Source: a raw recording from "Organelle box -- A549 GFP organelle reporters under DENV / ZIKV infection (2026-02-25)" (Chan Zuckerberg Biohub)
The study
Live A549 human lung adenocarcinoma cells, each well carrying one GFP-tagged organelle marker, are imaged in 3D every 6 h on a spinning-disk confocal in two uninfected wells, one Dengue-virus well and one Zika-virus well. The collection allows organelle and cell appearance to be compared across conditions.

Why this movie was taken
It is one field of uninfected control well A3, one of 17 uninfected fields with this marker (wells A3 and B3), and was not chosen for what it shows. Left panel: GFP-tagged NCLN, a marker for endoplasmic reticulum, as the archive's maximum projection, which may not span the whole cell depth; it is reduced in size, with gamma 0.7 and fixed contrast, and the brightest parts can saturate. Right panel: label-free phase of the same field, one plane, reconstructed from brightfield. Scale 0.352 µm per pixel. There are only 4 frames, at 0, 6, 12 and 18 h after the first frame, so cells can move, divide or detach unseen between frames. No nuclear, membrane or infection channel is shown, and no correction for bleaching, drift or focus was added. Fields of one well may overlap and are not independent replicates.

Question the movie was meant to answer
Without virus, what do the NCLN-GFP signal and the number, shape and arrangement of the cells look like over 18 h, and does any of this change?

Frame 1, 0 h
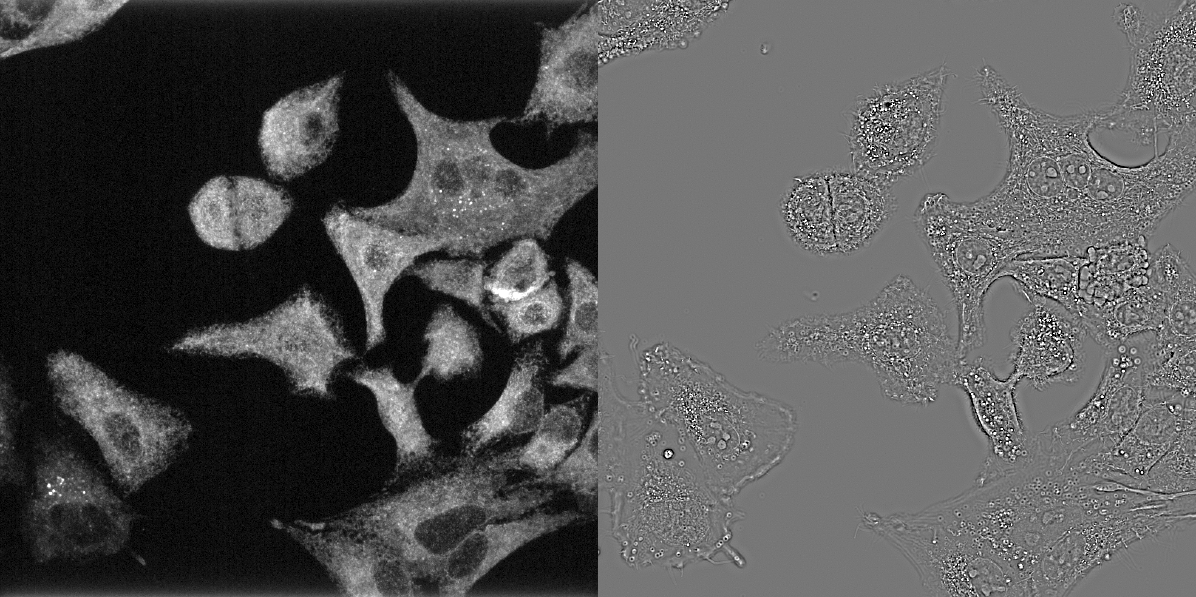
These A549 lung carcinoma cells carry GFP on NCLN (nicalin), an ER membrane protein. In other work it forms a complex with NOMO and TMEM147 that joins Sec61 in a translocon for multi-spanning membrane proteins (PMC7505659). Dengue and Zika build their replication sites from ER membrane, so this uninfected well shows how far the ER and cells change through growth, migration and division alone.

The culture is subconfluent and spread, with clustered cells beside open substrate. NCLN-GFP fills the cytoplasm and leaves nuclei as darker ovals, as expected for ER, although individual tubules are not resolved. Signal is dense around the nucleus and frays toward the edges; in the flat cells at lower left, phase shows a thin lamella reaching beyond it, so the ER thins out there. Several cells are elongated or tapered, suggesting polarized migration. One large cell holds three nuclei and a micronucleus-like body, which suggests an earlier faulty mitosis.

Two compact cells meet along a straight cleft, each with its own dim nucleus; they are probably sisters, but how long ago they divided cannot be read from one frame. In the cluster, a rounded cell is covered in blebs, and very bright NCLN-GFP, probably stacked or compressed cytoplasm, lines its contact with the neighbour below. Blebs occur in spreading, cytokinesis and apoptosis (PMC6391022), so its fate is open. Signal varies between cells, probably with expression and thickness. Puncta in a few cells could be tagged protein in aggregates or lysosomes, or autofluorescent granules; one marker cannot separate these.

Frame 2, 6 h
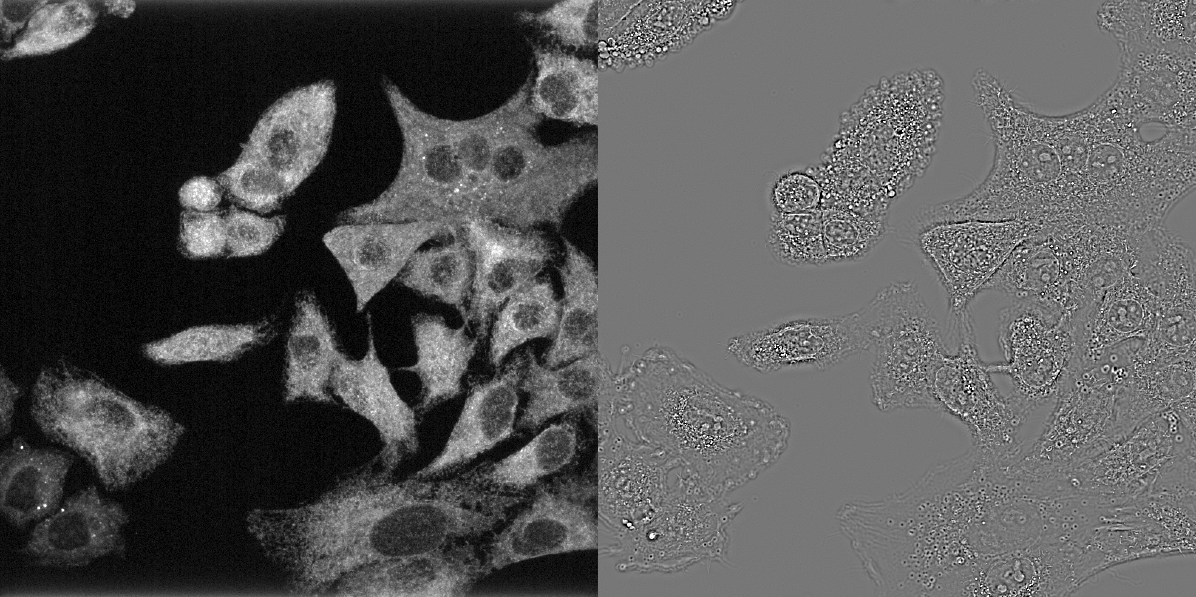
The cells are dividing, spreading and migrating, while the ER keeps its cytoplasm-filling, nucleus-excluding layout. The blebbing cell in the cluster appears to have flattened without blebs, so it was probably respreading, perhaps after mitosis, rather than dying. The very bright NCLN-GFP seam beside it has given way to a softer bright patch next to a nucleus, which favours compressed or stacked cytoplasm over a fixed aggregate.

The single tapered cell is replaced by a spindle cell and a broader one, still bridged by a thin lamella in phase, so it probably divided unseen. The dim, punctate cell at lower left had one broad, indented nuclear region and now appears as two dim cells with a compact nucleus each, again probably a division. The compact pair and its neighbour have gone from three cells to about five: two nuclei now lie in the neighbour's outline, and three bodies stand where the pair was. One of these is a smooth round cell about 15 µm across, which could be in or just out of mitosis, detaching or dying. If a member of the pair divided, the pair was not newly born at 0 h.

The triangular cell has shortened its tail, and a neighbour sends a thin process toward it, consistent with migration. Bright puncta are fewer in the large trinucleate cell, through turnover or a different projected depth.

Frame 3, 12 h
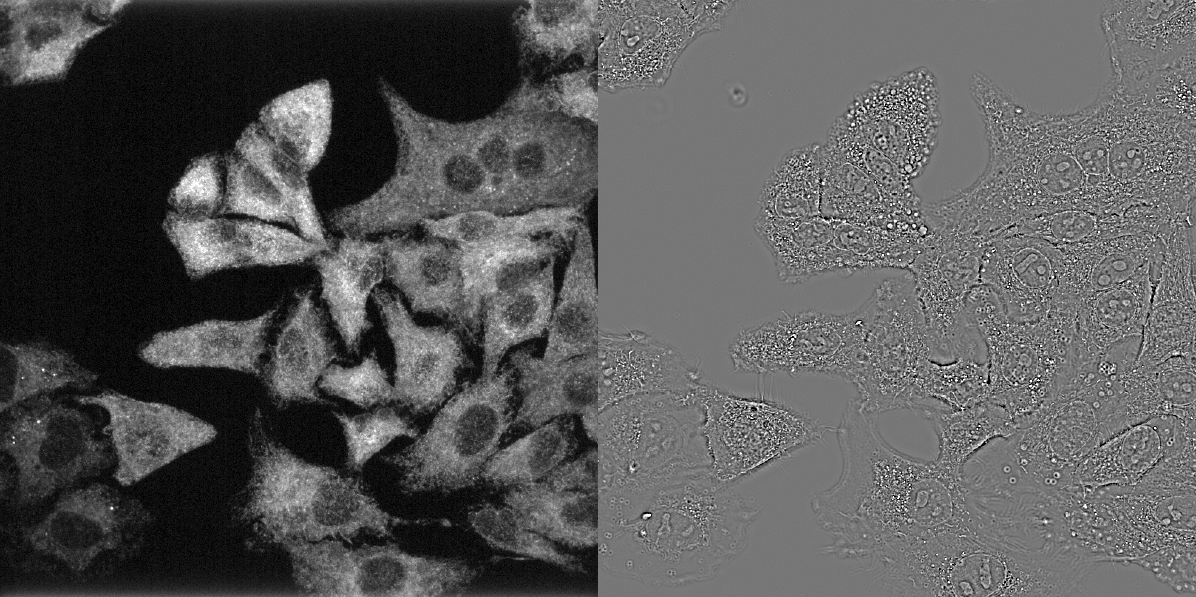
The uninfected cells keep spreading, migrating and probably dividing, and the small island has now joined the main group. Its roughly six cells have flattened and sent a tapered tip to the neighbouring sheet. A nucleated cell attached on a broad base sits where the small round one was, so respreading after mitosis is now likelier than death, although detachment and replacement during the gap remain possible.

Where the cell with a thin process lay at 6 h, two smaller, bright, angular cells now sit close together, probably daughters of an unseen division. The flat cell along the lower edge, whose nucleus was about 27 µm long at 6 h, is no longer recognizable; two cells with nuclei about 16 µm across flank a new gap there, so it too may have divided. At lower left, the bright cell with the broad lamella has pulled in to a compact triangle, with a frayed, apparently retracting edge behind it, as a migrating cell does when it releases its rear. The spindle cell has broadened, and phase shows lamellae filling many gaps in the NCLN-GFP signal, so neighbours can touch through ER-poor edges.

The large cell still holds three nuclei and a micronucleus in continuous cytoplasm; the sharp lines between nuclei in phase are their own envelopes pressed together, not cell borders, supporting true multinucleation. The dim lower-left cells stay dim and punctate, suggesting stable expression differences. Across these shape changes, the ER signal remains cytoplasm-filling and nucleus-excluding.

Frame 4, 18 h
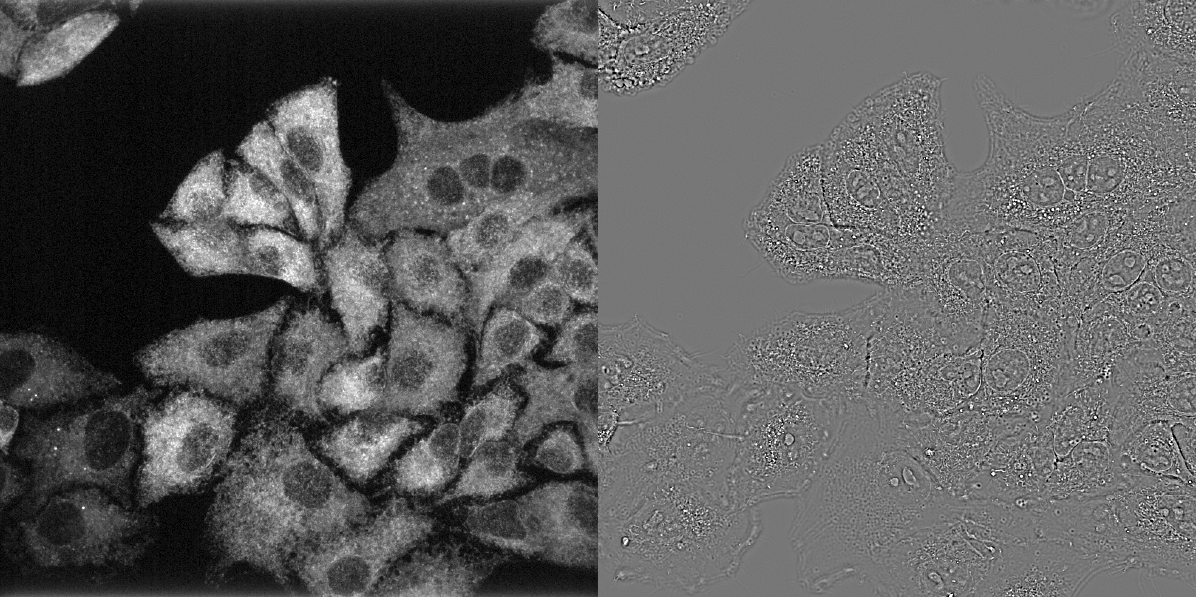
The uninfected cells are closing the gaps between them and approaching a local monolayer through spreading and probably division. The two small angular cells have grown from about 310 µm² each to roughly 430 and 510 µm² and now sit closely among their neighbours, which fits daughters growing and respreading. A broad cell below has spread into the former opening, and its NCLN-GFP thins to a lacy fringe there, so ER is reaching into the advancing lamella. The triangular cell that joined the island to the sheet has lost its pointed tip and become polygonal, probably as contacts replace its free edge. At lower left, the compact triangular cell is now rounded between neighbours and brighter, through thicker cytoplasm, more NCLN-GFP or both.

About four smaller cells occupy the area at lower right where two larger ones lay, some with nuclei pressed close together, suggesting unseen divisions or rearrangement. Thin NCLN-GFP rims outline some of these nuclei, as expected because the outer nuclear membrane is continuous with the ER. The island keeps about six cells; they have spread and their borders and nuclei are clearer, but it has not visibly gained members.

The large cell keeps its three nuclei, and its puncta partly recover, so their earlier drop was not lasting clearance. Over 18 h without virus, cell number, shape and packing change while the basic ER layout persists.

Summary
A549 cells carry NCLN-GFP in an ER that fills the cytoplasm, surrounds the nucleus and thins toward migrating edges. At 0 h the culture was sparse, with a blebbing rounded cell in a cluster, tapered cells and a compact pair, probably sisters of unknown age. By 6 h the blebbing cell appeared to have flattened, its bright seam had softened to a patch, a tapered cell and a dim cell had each been replaced by two, and a three-cell island had about five. By 12 h the island had about six cells and touched the main group, where it stayed at about six through 18 h; a flat cell with a very large nucleus had given way to cells with smaller ones. By 18 h spreading lamellae had closed many openings, though large areas stayed free of cells. By eye, cells rose from about 24 to about 40 including edge cells, and NCLN-GFP-covered area from about 38% to 62%, probably through division and spreading plus entry across the field edges. No unambiguous mitosis or death was caught. The ER was redistributed with each cell's shape, denser in compact cells and lacier in spread ones, without lasting reorganization.

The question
Partly answered. Without virus, NCLN-GFP stays cytoplasmic, excluded from nuclei and variable between cells in all four frames. Mean brightness of the covered area hardly changes, so what grows is the number and spread of cells. Comparing 0 h with 18 h shows this best, while 6 h and 12 h show flattening, shape change and joining. Two other uninfected fields, one in each well, also fill in (about 36% to 57% and 42% to 73% covered). Puncta in the multinucleate cell fall to 12 h and then partly recover, and compact cells often look brighter, probably through thickness as well as expression. The movie cannot establish division rates, because events fell in the 6 h gaps, or ER tubule structure and total NCLN, because projection, gamma and saturation limit both. One field also cannot represent the wells or show how infected cells differ.

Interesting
1. One large cell keeps three nuclei and a small micronucleus-like body in continuous cytoplasm, while its surroundings fill with smaller cells. The extra body favours a faulty mitosis over simple fusion, without excluding fusion. In other human cells multinucleation blocks proliferation (PMC8035210), but 18 h without division cannot show arrest here. Membrane and DNA labels, EdU and longer, faster imaging would test it.

2. Brightness appears to persist within local groups: the island stays bright as it gains cells, and the dim lower-left cells stay dim. It is not fixed, since a bright lower-left cell brightens as it compacts and the multinucleate cell dims by about a quarter. Daughters may inherit expression level, but thickness and uncertain lineage make this moderate to weak. Lineage tracking with volume-normalized GFP, or sorting and regrowing bright and dim cells, would test it.

3. At 12 and 18 h dark NCLN-GFP gaps separate many cells that phase shows touching or bridged by thin lamellae. ER-poor margins probably remain after contact. I am fairly sure of the gaps, less of the cause, since very thin ER may fall below detection. Membrane, actin and E-cadherin labels plus a second ER marker at higher resolution would test it.

